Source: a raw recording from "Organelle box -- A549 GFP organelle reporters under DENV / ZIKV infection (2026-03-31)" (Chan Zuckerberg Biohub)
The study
Live human lung adenocarcinoma cells (A549), each well carrying one GFP-tagged organelle marker, were imaged in 3D every 6 h on a spinning-disk confocal, in two uninfected wells, one with dengue virus and one with Zika virus. The collection allows organelles and cell shape to be compared across conditions. With this marker, the record lists 9 dengue fields (well C4) and 17 uninfected fields (wells A4, B4).

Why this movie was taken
It is one dengue field from well C4, not chosen for what it shows. Left: GFP-PEX3, a peroxisome marker, as a maximum projection that may not span the cells' whole depth; gamma 0.7, fixed contrast, brightest parts can saturate. Right: label-free phase, one plane, same field. No channel reports which cells are infected. Four frames, at 0, 6, 12 and 18 h after the first; filming began a few hours after virus was added, exact delay and dose not given. Scale 0.352 µm per pixel. Cells can move, divide or detach unseen between frames. No bleaching, drift or focus correction; fields of one well may overlap and are not independent replicates.

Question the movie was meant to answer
Do the number, brightness or distribution of peroxisomes, or the cells' shape, number or attachment, change over 18 h in the dengue well, and does any change differ from uninfected wells?

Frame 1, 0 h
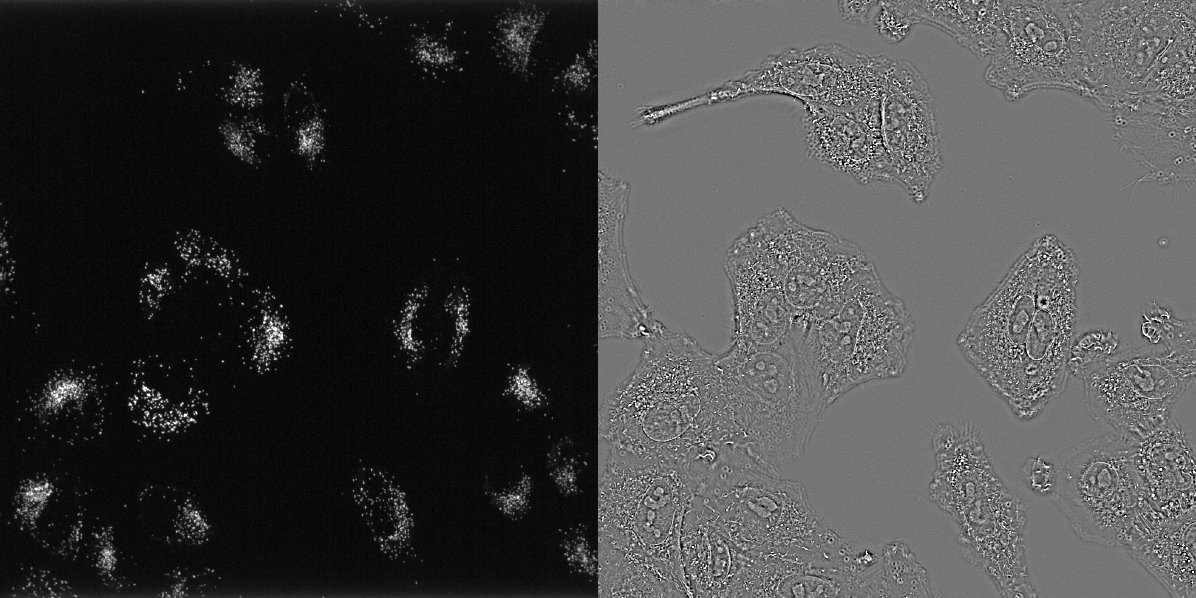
These A549 cells, flat lung epithelial cancer cells, are in what is probably the early phase of dengue exposure, and their peroxisomes still look abundant and discrete. Peroxisomes break down very-long-chain fatty acids, help make ether lipids and handle hydrogen peroxide. PEX3 sits in their membrane, where it docks PEX19, the carrier of newly made peroxisomal membrane proteins. In other work, peroxisomal MAVS helps trigger antiviral signalling and flavivirus infection lowers peroxisome numbers. Dengue and Zika capsids bind PEX19, but a Zika capsid that cannot bind it still depletes A549 peroxisomes, so the mechanism is open (PMC8874546). The movie asks whether any such loss, or a change in distribution or cell health, appears over 18 h.

GFP-PEX3 marks many separate puncta in most cells, usually densest on one side of the nucleus, probably near the microtubule-organising centre, with sparser ones around the nuclear edge. Cells already differ: one at the base of the central island has brighter, coarser, more separated puncta, while neighbours have finer, crowded ones. The diamond-shaped cell holds two adjacent nuclei flanked by peroxisomes, with one small refractile vacuole or droplet beside them.

Most cells are spread and attached in islands, with clear nuclei and nucleoli. One has a long, thin tail, probably a retracting rear. A few small, crumpled bodies hold almost no GFP-PEX3 and are more likely cell remnants than dying cells. Nothing identifies infected cells, and this is not a pre-infection baseline.

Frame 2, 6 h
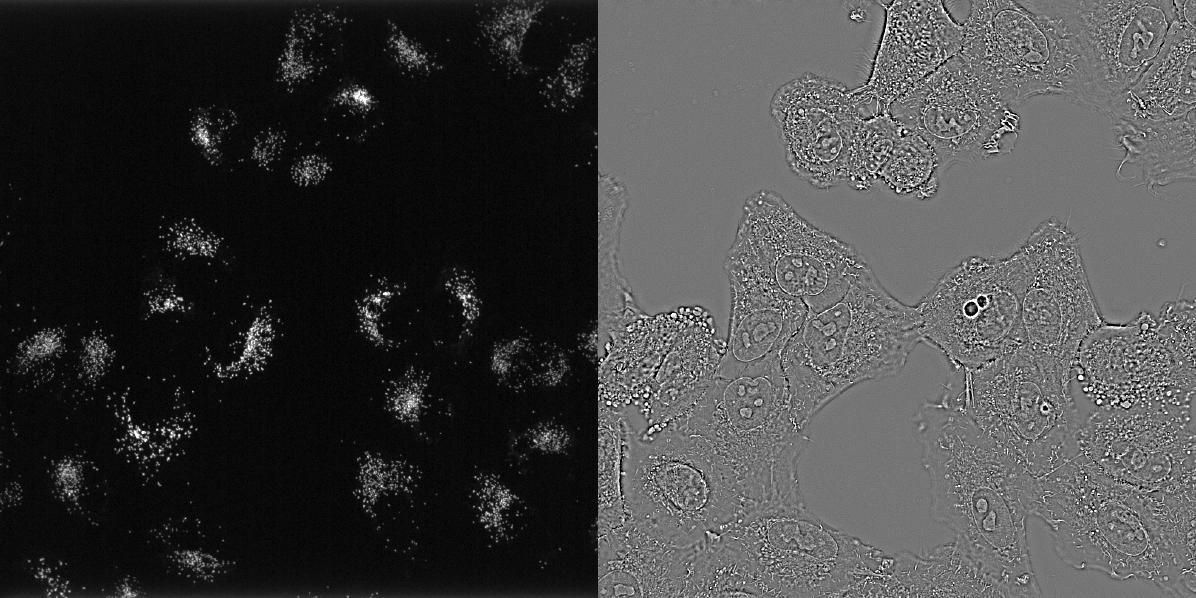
The cells keep growing and moving, and their peroxisomes stay numerous and discrete, with no field-wide loss: cells cover about 64% of the field against 53% at 0 h, and the GFP-PEX3 signal per covered area is nearly unchanged. Several cells probably divided: in the upper island, two small neighbours now hold similar, rounded clouds of puncta, and thick, bumpy-edged pairs at the left edge and right side hold two clouds near where one lay before. This fits a mother sharing existing peroxisomes between daughters, which would cut the number per cell without any viral effect. The divisions themselves fell between frames, and similar thick, bumpy pairs occur in uninfected wells.

Peroxisomes also shift within cells: in the central island's right-hand cell they now curve around the nucleus, probably carried along microtubules as it changes shape. The base cell keeps its coarse puncta.

The diamond's two nuclei have moved apart, from about 10 to 18 µm between centres, with their own peroxisome arcs and a possible boundary, so it may have been two closely apposed cells, perhaps sisters. Two larger refractile vacuoles or droplets now lie beside the left nucleus, where one smaller one lay between the nuclei before; their origin is unknown. The long tail is gone, probably retracted, and islands now touch. None of this is dengue-specific.

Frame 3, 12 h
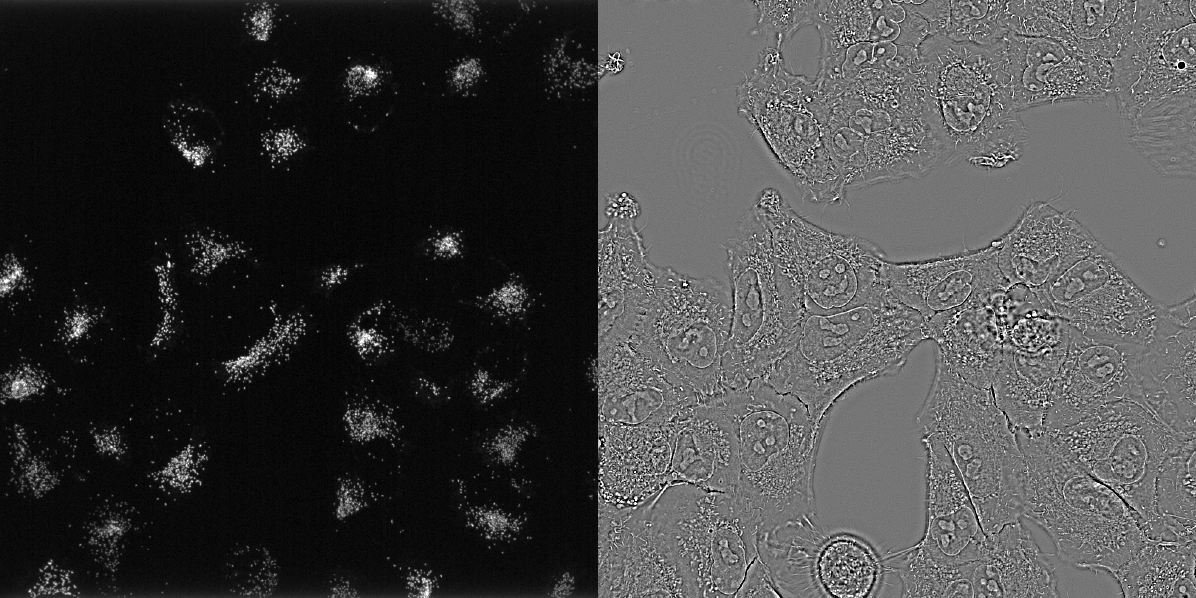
The population keeps growing, with no field-wide peroxisome loss: there are more nuclei than at 6 h, the central and right-hand islands have joined into one sheet, and nearly every cell still holds discrete GFP-PEX3 puncta. Where the bumpy, thick pairs lay at the left edge and right side there are now flat cells, which supports daughters respreading after division. One thick, bumpy-edged cell with loosely spread puncta still lies at the left edge, just below the old pair's place. In the upper island, where the two small neighbours lay, two clouds of puncta each sit beside two nuclei or nuclear lobes, so these probable daughters may have nuclei that re-formed in lobes.

A large round cell at the bottom is probably entering or in mitosis. Its puncta are dim and scattered to one side. Round cells in uninfected wells also hold scattered puncta, whereas in HeLa and HEK293 mitosis they gather at the spindle poles (PMC2633614). No pole clusters show here, though the cell is cut by the field edge and part may lie above the projected depth.

Peroxisomes follow cell shape. The central island's left-hand cell has lengthened, and its cloud is now a narrow column; its right-hand neighbour lines them along one side of its stretched nucleus, beside the gap, probably along reoriented microtubules.

Near where the vacuolated cell lay, there is now a granular, refractile clump with faint, sparse puncta. A flat cell with a bright, normal-looking cloud lies directly beside it, and another flat nucleus with its own puncta lies at its lower edge. The clump may therefore be a dying cell or debris lying over living ones; dengue as the cause is untested.

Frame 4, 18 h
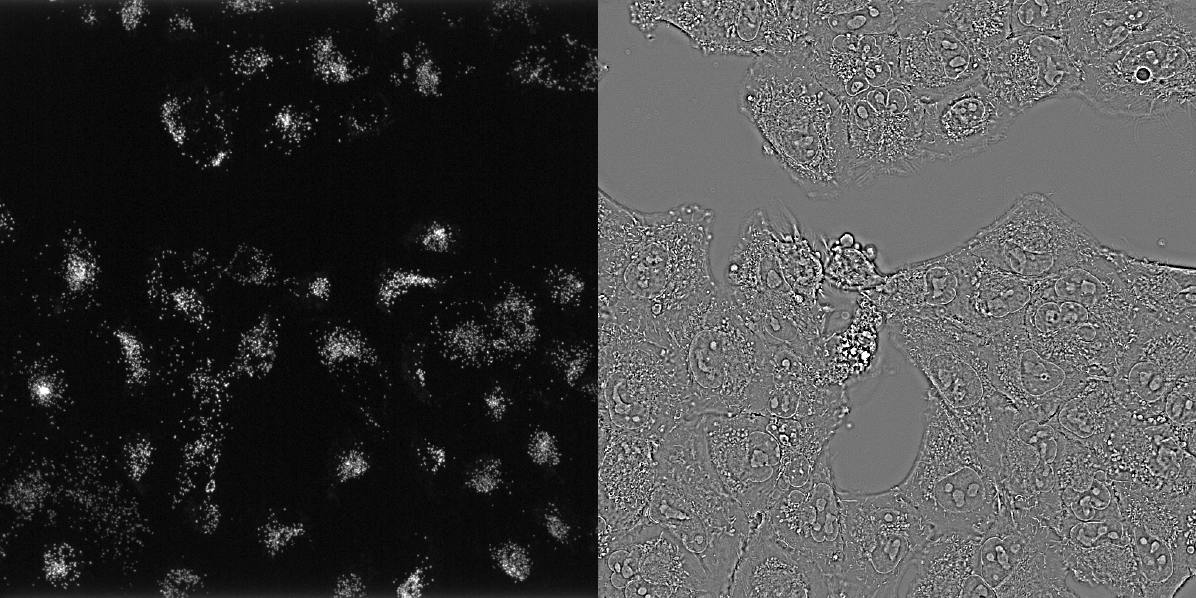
Peroxisomes remain numerous and discrete across the growing sheet, so these 18 h show no general peroxisome loss: cells now cover about 77% of the field, and GFP-PEX3 signal per covered area is within a tenth of its starting value. The round cell at the bottom is gone and flat cells occupy its place, consistent with a division between frames. Many nuclei are now lobed or split into close profiles around one peroxisome cloud, including those in the upper island. Lobed nuclei are also common in uninfected wells at this time, so they are not a dengue sign in themselves.

The sharpest change is beside the gap, where cells that were flat and stretched have given way to thick, granular bodies. The upper one carries round blebs and probable retraction fibres, and holds fewer, dimmer puncta; blebbing fits dying, though cells rounding or respreading around division also bleb. The lower body still holds abundant puncta, as if a cell had contracted with its peroxisomes inside. Along the gap's left edge, peroxisomes now spread in a long, loose trail past several nuclei, with small rings perhaps encircling a vacuole or droplet.

Placement and brightness vary more between cells: one left-hand cell gathers puncta into a tight focus. Below it, a flat cell holds dim, widely scattered ones, perhaps through flattening or lower GFP-PEX3 expression, while the granular cell at the left edge holds dim, loose ones without being flat.

Flat cells with clear nuclei now lie where the refractile clump was, favouring debris that shifted or a dead cell that was shed. No channel shows whether any of these cells is infected.

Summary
Peroxisomes in these A549 cells probably move along microtubules, shift as cells change shape and are shared between daughters at division. GFP-PEX3 marks their membranes, where PEX3 docks the import carrier PEX19.

At 0 h, islands of spread cells hold abundant, discrete puncta, mostly beside the nucleus. By 6 h, paired small clouds in neighbouring cells suggest recent divisions, and peroxisomes curve around one reshaped nucleus. By 12 h, the central and right-hand islands have merged into a sheet; one elongated cell holds a narrow peroxisome column, and a rounded, probably mitotic cell has dim, scattered puncta. By 18 h, flat cells occupy that site, more separate peroxisome clouds are visible than at the start, and many nuclei are lobed.

Damage, if any, is local. A refractile clump at 12 h has gone by 18 h, when two thick, granular bodies, one blebbing, lie beside the gap where flat, stretched cells had been. They may be dying or rounding. Most cells remain attached.

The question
The movie answers this partly. Peroxisomes show no general loss: GFP-PEX3 signal per cell-covered area stays within a tenth of its 0 h value in all four frames, and detected puncta rise as cells spread. Dense clouds hide some puncta, so counts per cell are rough. Distribution changes cell by cell, most clearly at 12 and 18 h, without one shared direction. Cell cover rises from about 53% to 77%, so growth and attachment continue, with local rounding or possible death at 12 and 18 h.

Compared with three uninfected fields (two in A4, one in B4) and two more dengue fields, nothing stands out as dengue-specific. From 0 to 18 h, signal per covered area changed by about −5 to +5% in the three dengue fields and 0 to +16% in the uninfected ones. The A4 fields were brighter from the start, so differences in level may reflect the well. Cover reached 77–84% in the dengue fields and 85–96% in the uninfected ones, too close, with too few wells, to call slower growth. Round cells, lobed nuclei, bumpy pairs and granular bodies occur in uninfected wells too. Infected cells are unmarked, so a loss confined to them, or occurring later, remains possible.

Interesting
1. In the upper island, two neighbouring peroxisome clouds each lie beside two nuclear profiles at 12 h, and about three at 18 h, where two small probable daughters lay at 6 h. These could be lobed or multiple nuclei after faulty chromosome segregation, or overlapping cells. Confidence is moderate; lobed nuclei also appear in uninfected wells, so this is probably a trait of the line or of recent division. DNA and membrane dyes with z-stacks would distinguish these.

2. The cell at the base of the central island keeps more separated puncta than neighbours at 0 and 6 h: nearest neighbours are about 1.6 µm apart against 1.2–1.4 µm. They are also about twice as bright as those in the dimmest cells, though the right-hand cell matches that brightness at 6 h. It may have larger or clustered peroxisomes, or more GFP-PEX3. The cause is uncertain; PMP70 and catalase staining at super-resolution, compared with reporter level, would test it.

3. At 18 h, lower-left cells, one flat and one granular, hold dim, widely scattered puncta, while one nearby cell gathers them into a tight focus. Microtubule organisation, cell-cycle stage, cell shape or infection could explain this. The contrast is clear, the cause unknown; staining tubulin, centrosomes and dengue envelope or NS3 protein in the same cells would separate these explanations.

